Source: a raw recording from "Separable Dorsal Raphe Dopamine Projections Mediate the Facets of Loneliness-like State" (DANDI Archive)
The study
The authors image central amygdala neurons in freely moving DAT-Cre mice and ask how dorsal raphe dopamine input and social isolation affect the way these neurons represent social and non-social stimuli. Dopamine neurons express red-light-gated ChrimsonR, or tdTomato as control.

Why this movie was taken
It is one of many sessions covering group-housed mice with or without red light, and mice after 24 h of isolation. This one is male C406 (ChrimsonR, intermediate rank, P129), group-housed, day 2, light-stimulation session. By protocol, the clip falls in the phase with an unfamiliar juvenile mouse under one cup and a new object under another. One-photon miniature microscope through a GRIN lens; neurons express GCaMP7f and brighten when active. Left: spatially filtered fluorescence. Right: same field, each pixel minus its 25th percentile in the clip, so steady brightness is removed. The outer ring is the lens rim and can flicker with motion; the filter makes dark halos round active cells. The clip runs 0 to 59.7 s, starting 8.2 min into a 16 min session; 200 frames, about 0.3 s apart, each averaging 6 raw frames. The authors had already motion-corrected the movie. Scale, behaviour and light-pulse times are not given. The excerpt was not chosen for its content and may be uneventful.

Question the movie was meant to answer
Which parts of the field change in brightness during this minute, when, and can local cell activity be told apart from motion or whole-field changes?

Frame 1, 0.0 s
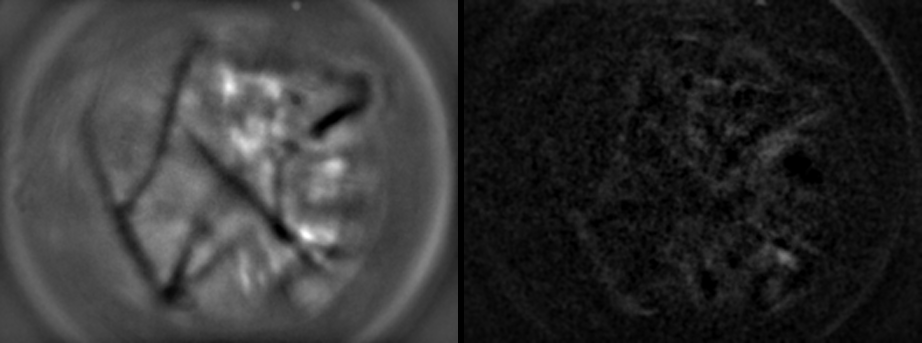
The central amygdala is a mostly GABAergic nucleus whose neurons inhibit one another and project to brainstem and forebrain targets that shape defensive, appetitive and social behaviour. Dorsal raphe dopamine neurons innervate it; in other work their axons can also release glutamate, so ChrimsonR activation could act through fast excitation as well as slower dopamine receptor signalling. Here the mouse can explore a juvenile or an object, and the experiment asks which neurons respond. When a neuron fires, calcium enters through voltage-gated channels and GCaMP7f brightens within a fraction of a second, then fades more slowly, so single spikes merge at this frame rate.

Labelled tissue shows brightest on one side of the field, in patches that probably combine cell bodies, neuropil and out-of-focus cells. Blood vessels cross it as dark branching lines because haemoglobin absorbs light and vessels hold no indicator; they also serve as landmarks for motion.

Most of the population is near its own low level for this minute. One compact patch beside the lower end of the diagonal vessel is modestly elevated, perhaps a neuron active or still decaying. Fainter streaks along the upper vessel and lens rim more likely reflect slight tissue displacement. One frame cannot settle either reading, or show whether light is on.

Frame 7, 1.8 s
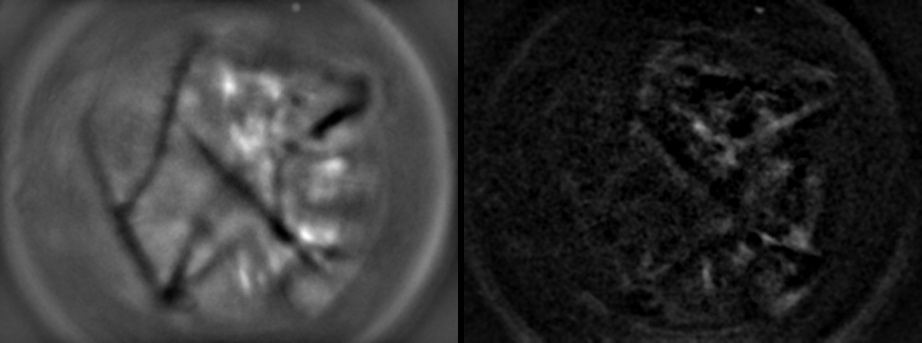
A few local sources, probably individual neurons or small groups, brighten at different moments, so no single shared onset stands out. The spatial filter removes any uniform change in brightness, so a diffuse field-wide rise could not be seen here. Near the lower end of the diagonal vessel, the patch elevated at the start weakens over about a second, as expected if its calcium was already being cleared. Meanwhile a neighbour across the thin vessel branch appears by 0.6 s and stays bright. A second compact source, within the bright cluster above the diagonal vessel, rises at 0.9 s and softens by 1.5 s. Its quick rise and slower fade suit a brief burst of spikes, though small shifts could contribute.

At 1.8 s the tissue itself probably shifts: bright and dark bands abruptly outline vessels and cluster edges together, a pattern that neuronal firing would not produce. The apparent activity in the upper cluster at this moment is therefore unreliable. Whether dopamine-axon stimulation or the juvenile drove the earlier events cannot be told.

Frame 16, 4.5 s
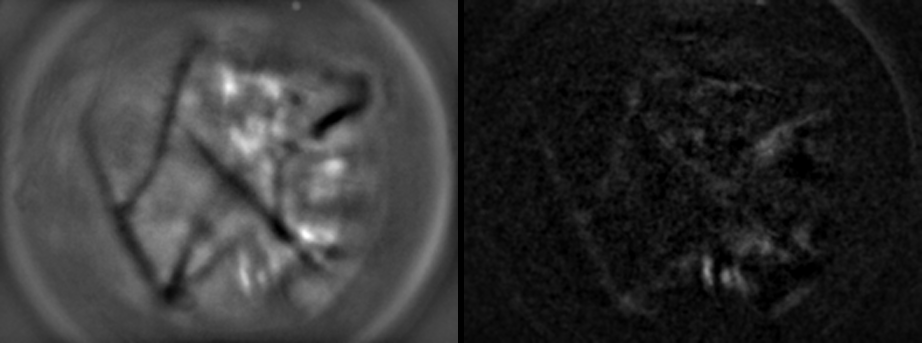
Two neighbouring sources below the lower end of the diagonal vessel become active in turn. The first, an elongated source already faint at 1.8 s, brightens sharply by 2.4 s, stays near its peak until about 3.0 s, then dims gradually but is still elevated at 4.5 s. This fast rise and slow fall fits a burst of spikes followed by calcium clearance in one neuron, or a few unresolved ones. A paired patch beside it emerges by 3.6 s and strengthens by 4.2 s, while the first is fading, so the two are probably separate cells. Staggered input or release from local inhibition could explain the delay, but one sequence cannot show that they are connected.

The vessel and cluster outlines seen at 1.8 s largely disappear by 2.7 s, supporting a brief tissue shift, while the first source keeps its place and outlasts them. The band returning along the upper vessel by 4.2 s is more doubtful. The rest of the field shows no shared rise.

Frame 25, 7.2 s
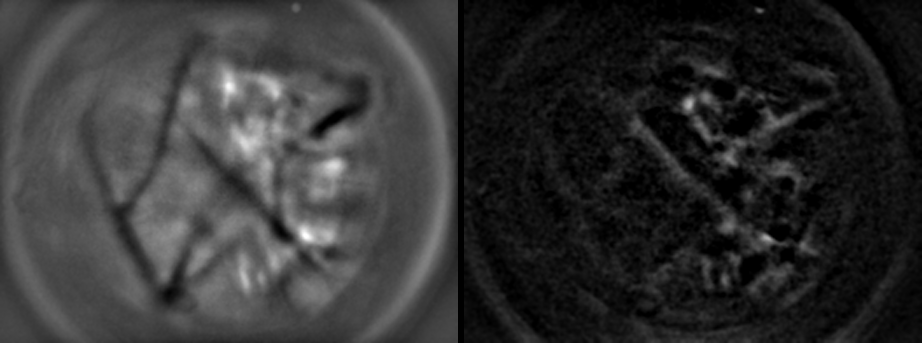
Two neighbouring neurons, or small groups, in the upper bright cluster probably fire almost together. Both stand out as compact sources at 6.3 s; by 6.6 s one has brightened further while the other has begun to dim, so they are probably separate cells with different spike trains. Vessel edges are nearly unmarked in those two frames, making this the clearest local activity so far in that cluster. Shared input could explain the near-coincidence, but light and behaviour are unknown. Their exact onset is unclear because one is already faintly visible at 6.0 s, when the tissue appears displaced.

The pair below the diagonal vessel declines slowly, and traces remain at 7.2 s. That is long for GCaMP7f after one brief burst, so continued low-rate firing probably sustains the calcium.

At 7.2 s the tissue probably shifts again, outlining the diagonal vessel and cluster edges together. The upper pair looks weaker, but motion makes its decay hard to judge.

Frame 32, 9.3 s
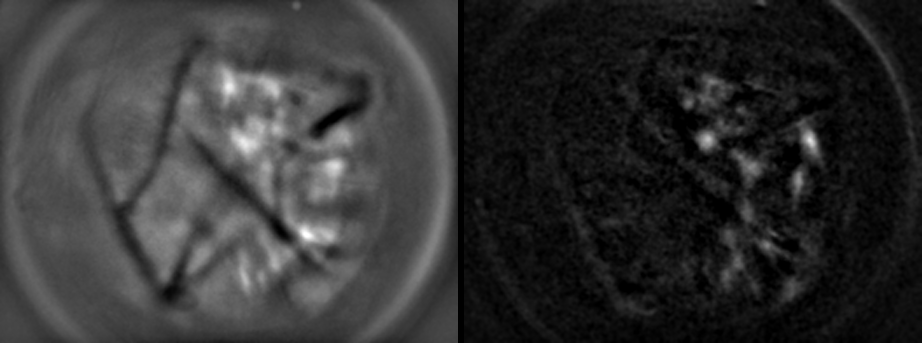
Several neurons, or small groups, on the densely labelled side become active within about a second of one another, the broadest local recruitment so far. In the upper cluster, a source just below the earlier pair emerges at 7.8 s, peaks near 8.4 s and softens by 9.3 s. Toward the lens edge, one elongated source is already rising at 7.2 s and peaks near 8.7 s; its neighbour starts near 8.1 s and peaks at about 9.3 s, so they are probably separate cells, perhaps stretched by lens aberration. A more diffuse patch between these groups, possibly neuropil or deeper cells, rises from about 8.1 s too.

The tissue is nearly still at 7.8 s, shifts strongly at 8.1 s and settles again by 8.7 s, while these sources persist, which favours calcium over motion. The earlier pair also outlasts these shifts before dimming, supporting real activity.

The sparsely labelled side stays low, but the spatial filter would hide a uniform rise, so only the local part of this recruitment can be judged. Shared excitation or disinhibition of a subset could explain the clustering, but neither light nor behaviour can be assigned as its cause.

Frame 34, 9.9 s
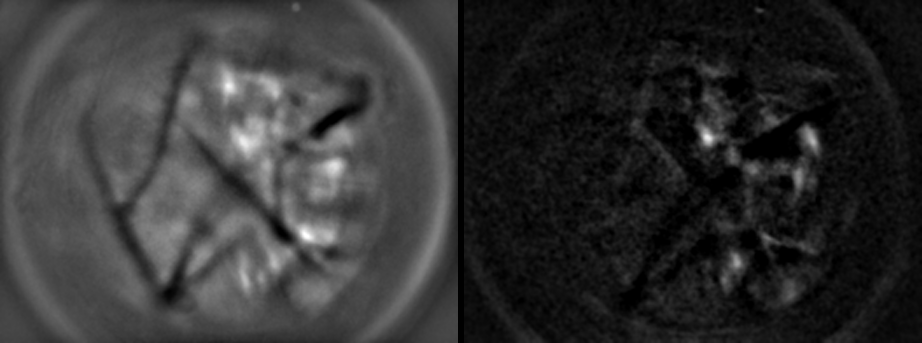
The neurons recruited over the previous seconds are probably still clearing calcium. At 9.6 s the upper-cluster source and the elongated pair near the lens edge keep their places and much of their brightness, as expected if GCaMP7f is fading slowly or weak firing continues. By 9.9 s the lens-edge pair is dimmer, more clearly in the later-peaking cell. A source below the diagonal vessel brightens steadily through 9.9 s and becomes compact, so a cell there may be joining in.

Dark bands spread along the short vessel, parts of the diagonal vessel and a branch on the sparsely labelled side between 9.3 and 9.9 s. Inhibition of neurons would not follow vessels. Sideways sliding of the tissue should give each vessel paired bright and dark flanks, and these are mostly missing, so a brief change of focus or tilt, or more blood in several vessels at once, explains the bands better; the movie cannot separate these. Filter halos beside the bright lens-edge cells may deepen the band along the short vessel. The broken-up diffuse patch therefore cannot be read as silencing.

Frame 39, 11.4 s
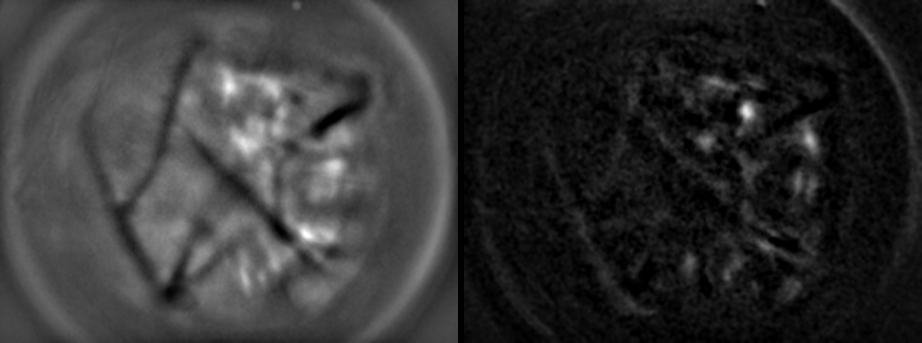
A neuron, or tight group, in the upper cluster beside the short thick vessel probably starts a new burst of spikes as cells recruited earlier clear their calcium. It is barely detectable at 10.8 s, distinct at 11.1 s and the brightest source by 11.4 s, so calcium is still rising. Vessel edges are faint at 11.1 s, so its onset is unlikely to be motion, although a renewed shift at 11.4 s may exaggerate its peak.

The neighbouring upper-cluster source, still bright at 10.2 s, fades in steps to a weak remnant. Its decline while the new cell rises makes a shared drive to both at this moment unlikely; local inhibition could contribute, but this is untested. The lens-edge cells fade more slowly, perhaps sustained by continued firing. Below the diagonal vessel, one source dims while a fainter neighbour emerges by 11.1 s.

The broad dark bands of 9.9 s largely disappear by 10.8 s. Lasting vessel dilation or silencing is therefore unlikely, though a brief change in focus or blood content would still fit.

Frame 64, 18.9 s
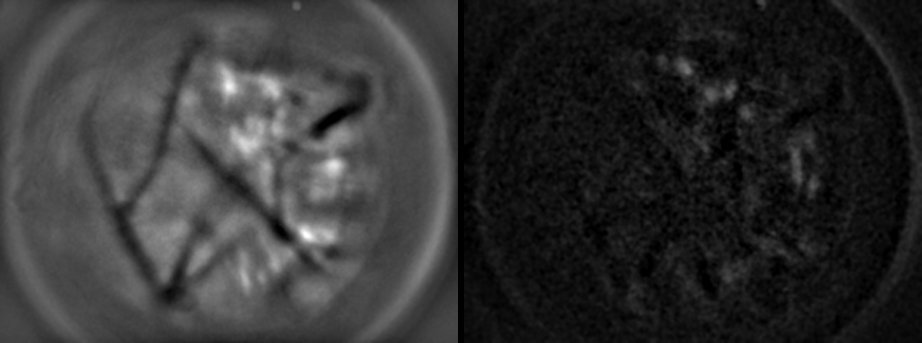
Activity in the upper cluster passes gradually from one neuron, or tight group, to others. The cell that burst beside the short thick vessel peaks near 11.4 s, stays prominent through 13.8 s, then declines to a faint remnant by 18.9 s. Seven seconds is long for GCaMP7f clearance after one brief burst, so its firing probably tapered off rather than stopped. It fades in place at 12.6 and 13.8 s, when vessel edges are weak, supporting real activity.

A neighbour nearer the upper vessel is active by 13.8 s and persists, joined by a close companion by 17.7 s; a third source farther along the cluster also appears then. Tissue displacement outlines vessels at 16.5 and 17.7 s, but these sources remain at 18.9 s when the outlines have largely gone.

Below the diagonal vessel, activity subsides. Near the lens edge, the upper source fades while the lower elongated pair persists, perhaps with renewed firing. This staggered turnover fits differing inputs or local inhibition better than one shared drive, but the cause remains unknown.

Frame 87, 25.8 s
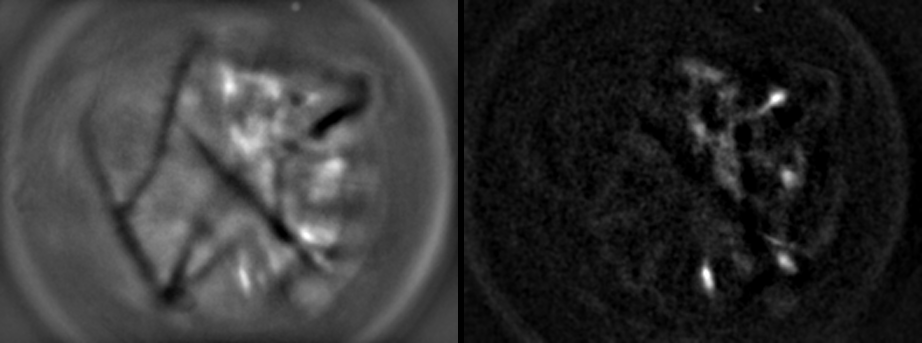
Several separated neurons, or small groups, are recruited almost together, making this the strongest local activity so far. One lies beside the short thick vessel, apart from the cell that burst there at 11 s; one is near the lens edge, one by the lower end of the diagonal vessel and an elongated one farther below it. All four begin to brighten between about 24.3 and 24.9 s. The source by the vessel end rises fastest and is past its peak by 25.8 s, while the others are still climbing. Two of these sites have been active before: the vessel-end patch at the very start, and the elongated source in its burst near 2.4 s, with the same place and shape. A diffuse band in the upper cluster, probably neuropil or deeper cells, also starts by 24.6 s. Such tight onsets suggest brief shared excitation or disinhibition of a subset, but neither light nor behaviour is known.

Tissue displacement comes and goes from 19.2 to 22.8 s and has relaxed by 23.7 s. The tissue is nearly still as the four sources start, which favours calcium over motion. The streak joining the source beside the thick vessel to the cluster could be a process or residual displacement.

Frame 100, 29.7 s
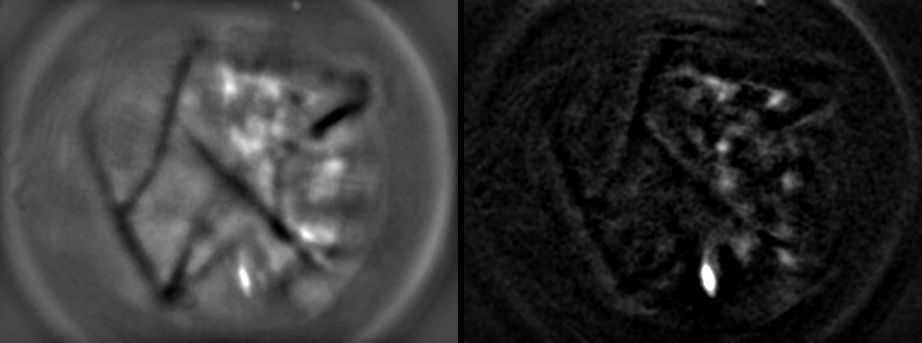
The neurons recruited together from 24.6 s now diverge, so any shared drive did not hold them in step. The elongated source below the diagonal vessel keeps gaining brightness until it levels off near 29 s. One burst would already be fading, so this neuron, or tight group, probably keeps firing and accumulating calcium, although its centre reaches the display limit. The dark halo around it comes from the filter and is not evidence that neighbours are inhibited. Meanwhile, the cell at the diagonal vessel's lower end fades from 25.5 s and the one beside the short thick vessel from about 26.4 s; each has lost about half its signal by 29.7 s, as expected if firing tapers off. The lens-edge cell holds its level until 28.5 s and then drops by half, partly as the tissue moves.

In the upper cluster, a compact source becomes distinct at 29.1 s, when vessel outlines are weak, and persists through a renewed shift at 29.7 s, so new local firing is likely. The diffuse band noted earlier waxes and wanes with the diagonal vessel's outline and breaks up at 29.1 s, so displacement probably contributes to it.

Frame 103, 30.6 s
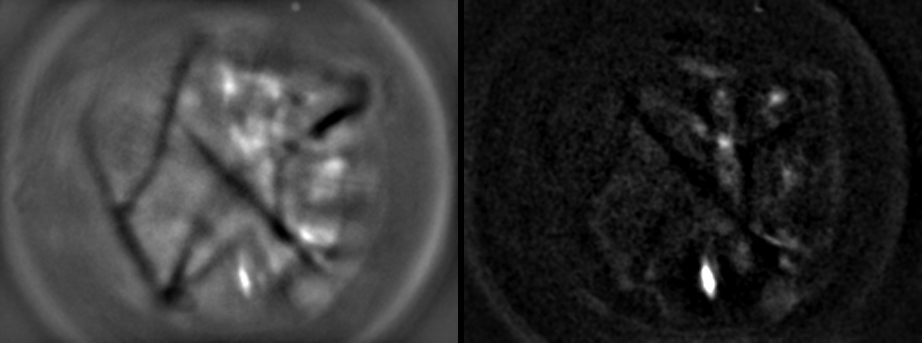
Two neurons, or tight groups, probably stay active while the tissue moves around them. The elongated source below the diagonal vessel remains very bright with little visible decay, so its firing probably continues, although display saturation could hide a small decline. In the upper cluster, the compact source that became distinct at 29.1 s keeps its place and most of its brightness. The displacement pattern changes between 30.0 and 30.3 s: outlines along the upper vessel fade, while the diagonal vessel becomes a dark band. A source that survives both patterns is more likely to hold raised calcium than to be a motion edge, which strengthens the earlier reading.

The cell beside the short thick vessel also persists. The lens-edge cell and the patch near the diagonal vessel's lower end look weaker, consistent with calcium clearance, but the shift makes their decay uncertain. The patch below the compact source stretches into a wedge as the vessels darken, and a thin streak appears along a vessel edge; both probably reflect displacement rather than newly recruited neurons.

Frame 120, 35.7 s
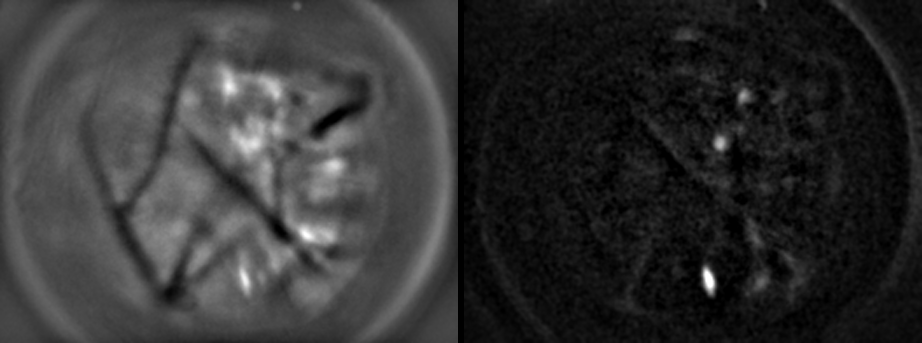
Activity narrows to a few neurons, or tight groups, while one new cell joins. In the upper cluster, a neuron next to the cell beside the short thick vessel starts to brighten near 32.1 s, peaks by about 33.5 s and persists at 35.7 s. Its older neighbour fades to a trace over the same seconds, but it has been fading since about 26.4 s and does not dim faster when the new cell fires. The two are probably separate cells with different inputs, and their exchange gives no sign that one inhibits the other.

The compact source first distinct at 29.1 s stays bright and looks rounder at 34.8 and 35.7 s, when outlines are weaker, as expected for a cell body. The wedge below it returns with the shift at 33.9 s and then fades, supporting displacement. Below the diagonal vessel, the elongated source passes its plateau at about 31 s and declines steadily, to roughly half to two thirds of its peak by 35.7 s. So slow a fall suggests firing that tapers off, though slow calcium removal after a large load could contribute. Lens-edge activity subsides. Faint patches at the diagonal vessel's lower end remain doubtful.

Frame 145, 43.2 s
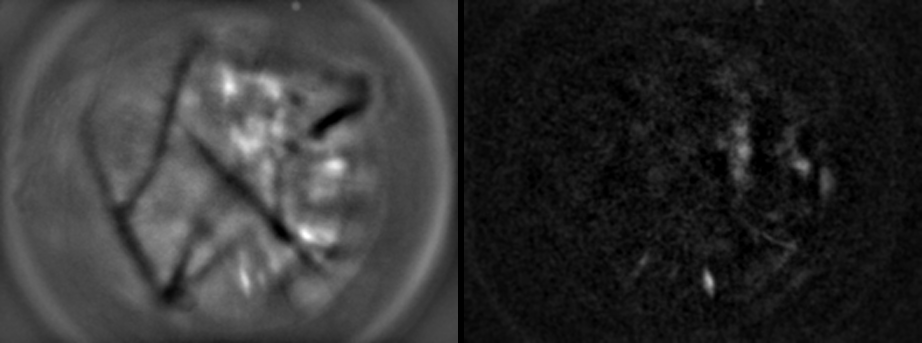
A second group of separated sources is recruited almost together, with onsets between about 39.3 and 39.9 s while the tissue is nearly still. A compact patch just above the diagonal vessel's lower end starts first, peaks at 39.9 s and is nearly gone two seconds later, as after a short burst. Two lens-edge sources follow; the outer peaks near 40.8 s and the inner near 41.7 s, so they are probably separate cells. A beaded column beside or over the thin vessel rises in the same second and holds its place through 43.2 s. Its onset together with these sources favours cells, dendrites or neuropil, but vessel narrowing or reduced blood volume remains possible because this strip was dark at 38.1 s. Brief shared excitation or disinhibition could explain the clustering; neither light nor behaviour is known.

Earlier, in the upper cluster, the compact source first distinct at 29.1 s fades from 36.9 s to a trace by 39.6 s. A cell nearer the upper vessel fires again: the site that was brighter of the pair at 6.6 s rises within about 0.6 s to a peak at 37.8 s and halves in about two seconds. Below the diagonal vessel, the elongated source keeps shrinking but remains visible at 43.2 s.

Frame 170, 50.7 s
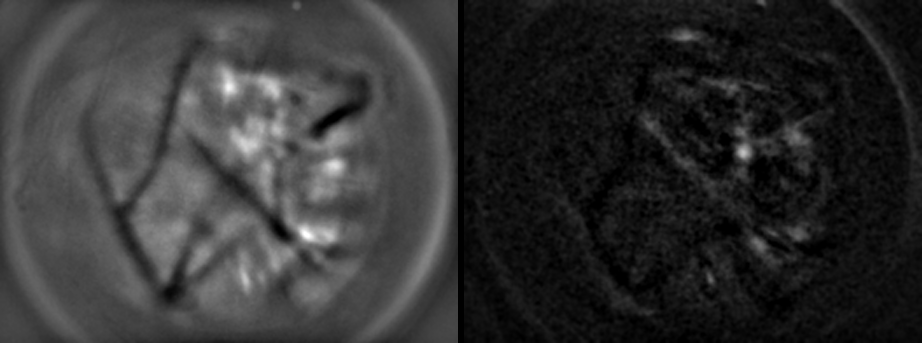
A neuron, or tight group, within the column beside the thin vessel probably fires a new burst just before 50.7 s. A compact source there is visible at 43.2 s and fades slowly in place, then rises again from 49.8 s to a round peak at 50.4 s. The tissue is nearly still as it rises. This favours a cell in part of the column over vessel narrowing, although the surrounding band fades and could still be neuropil or vascular. The patch across the thin branch at the diagonal vessel's lower end, active in the first two seconds of the clip, brightens weakly at the same time; the patch beside it is uncertain.

Tissue displacement comes and goes, strongest at 47.4 to 48.3 s, with quiet moments at 44.7, 46.5 and 48.6 s. A patch near the upper rim grows from about 45 to 48 s and then fades slowly. It survives the quiet moments in place, so a cell blurred by the lens edge is more likely than motion alone. Of the lens-edge pair, the inner source fades slowly and the outer is faint by 48.3 s, consistent with calcium clearance. A patch beside the thick vessel peaks near 48.0 s, persists at 48.6 s and recurs at 50.7 s, so a cell is probably active there. The elongated source below the diagonal vessel dwindles to a trace.

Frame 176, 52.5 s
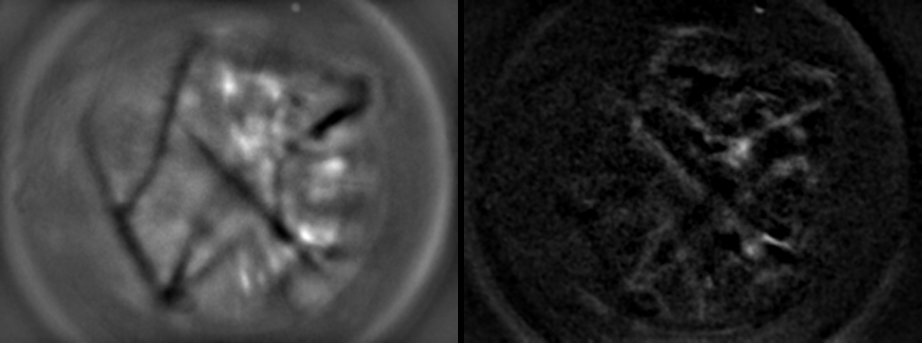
A neuron, or tight group, at the diagonal vessel's lower end probably fires a short burst. Its patch strengthens from 51.0 s, becomes compact and peaks around 51.9 s, then dims by 52.2 s. It is strong at 51.6 and 51.9 s, when the vessel outlines are weak, so this patch is now better supported as activity. Its fainter partner across the thin branch stays at a steady low level through 52.2 s and shows no comparable rise, so the two are probably separate cells.

The neuron beside the thin vessel stays round and in place through 52.2 s, with only modest dimming, so weak continued firing probably slows its decay. The patch near the thick vessel is also compact at 51.3 and 51.6 s, favouring a cell there, then fades.

The diagonal vessel itself brightens at 51.3 to 51.6 s, probably from a focal shift, though a passing change in blood content is possible. At 52.5 s the tissue shifts abruptly, so the wedge and sharp streaks then are not new firing.

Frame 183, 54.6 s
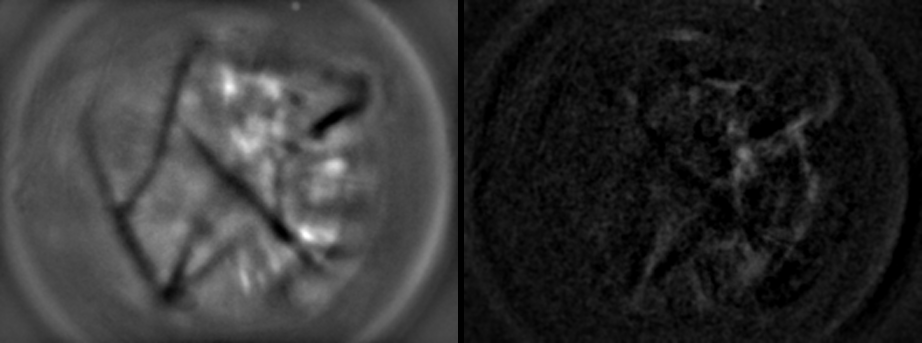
Local activity winds down: two neurons, or tight groups, are probably clearing calcium, and no new firing stands out. The cell at the diagonal vessel's lower end dims in place from 52.5 to about 53.4 s and is no longer distinct by 54.3 s. This completes the decay of the short burst peaking near 51.6 to 51.9 s and suits GCaMP7f clearance without much further firing.

Tissue displacement holds through 54.0 s, then largely relaxes within 0.3 s. The sharp streak beside the vessel nearly vanishes with it, too abruptly for calcium clearance, and the patches nearer the lens edge also weaken, so they are doubtful as activity.

Beside the thin vessel, the wedge shrinks as the tissue settles, leaving a dim, compact source at 54.3 and 54.6 s. The cell there probably still holds slightly raised calcium, with displacement having exaggerated its signal. A faint tail along the vessel could be neuropil or a vascular change. New outlines at 54.6 s suggest another small shift.

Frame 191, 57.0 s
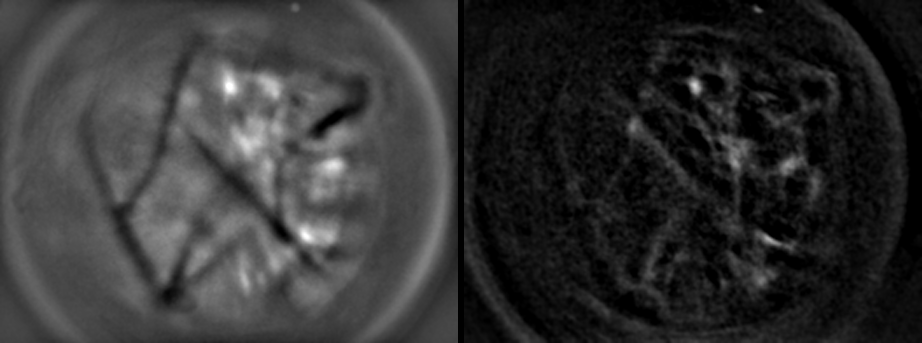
One neuron, or tight group, in the upper cluster probably starts to fire, ending the lull. Its signal begins to rise at 56.4 s, is compact at 56.7 s, when vessel outlines have largely relaxed, and is brighter in the same place at 57.0 s. Its steady climb through both a still and a displaced frame makes calcium entry a better explanation than motion. A second, equally bright patch beside it is distinct at 56.7 s only. Losing its signal within 0.3 s is too fast for GCaMP7f clearance, so tissue motion must have either hidden a real source or briefly created this one. Near-simultaneous firing of two cells is therefore possible but not established; light and behaviour remain unknown.

The cell beside the thin vessel keeps a weak, round signal at 54.9 and 56.7 s and becomes a wedge only when the tissue shifts, so low calcium persists without a clear new burst.

Displacement outlines the vessels and lens rim from 55.2 to 56.4 s and again at 57.0 s. A lens-edge patch strengthens by 56.1 s, weakens as the tissue settles and returns with the shift, so motion contributes, though its faint remnant at 56.7 s leaves room for activity.

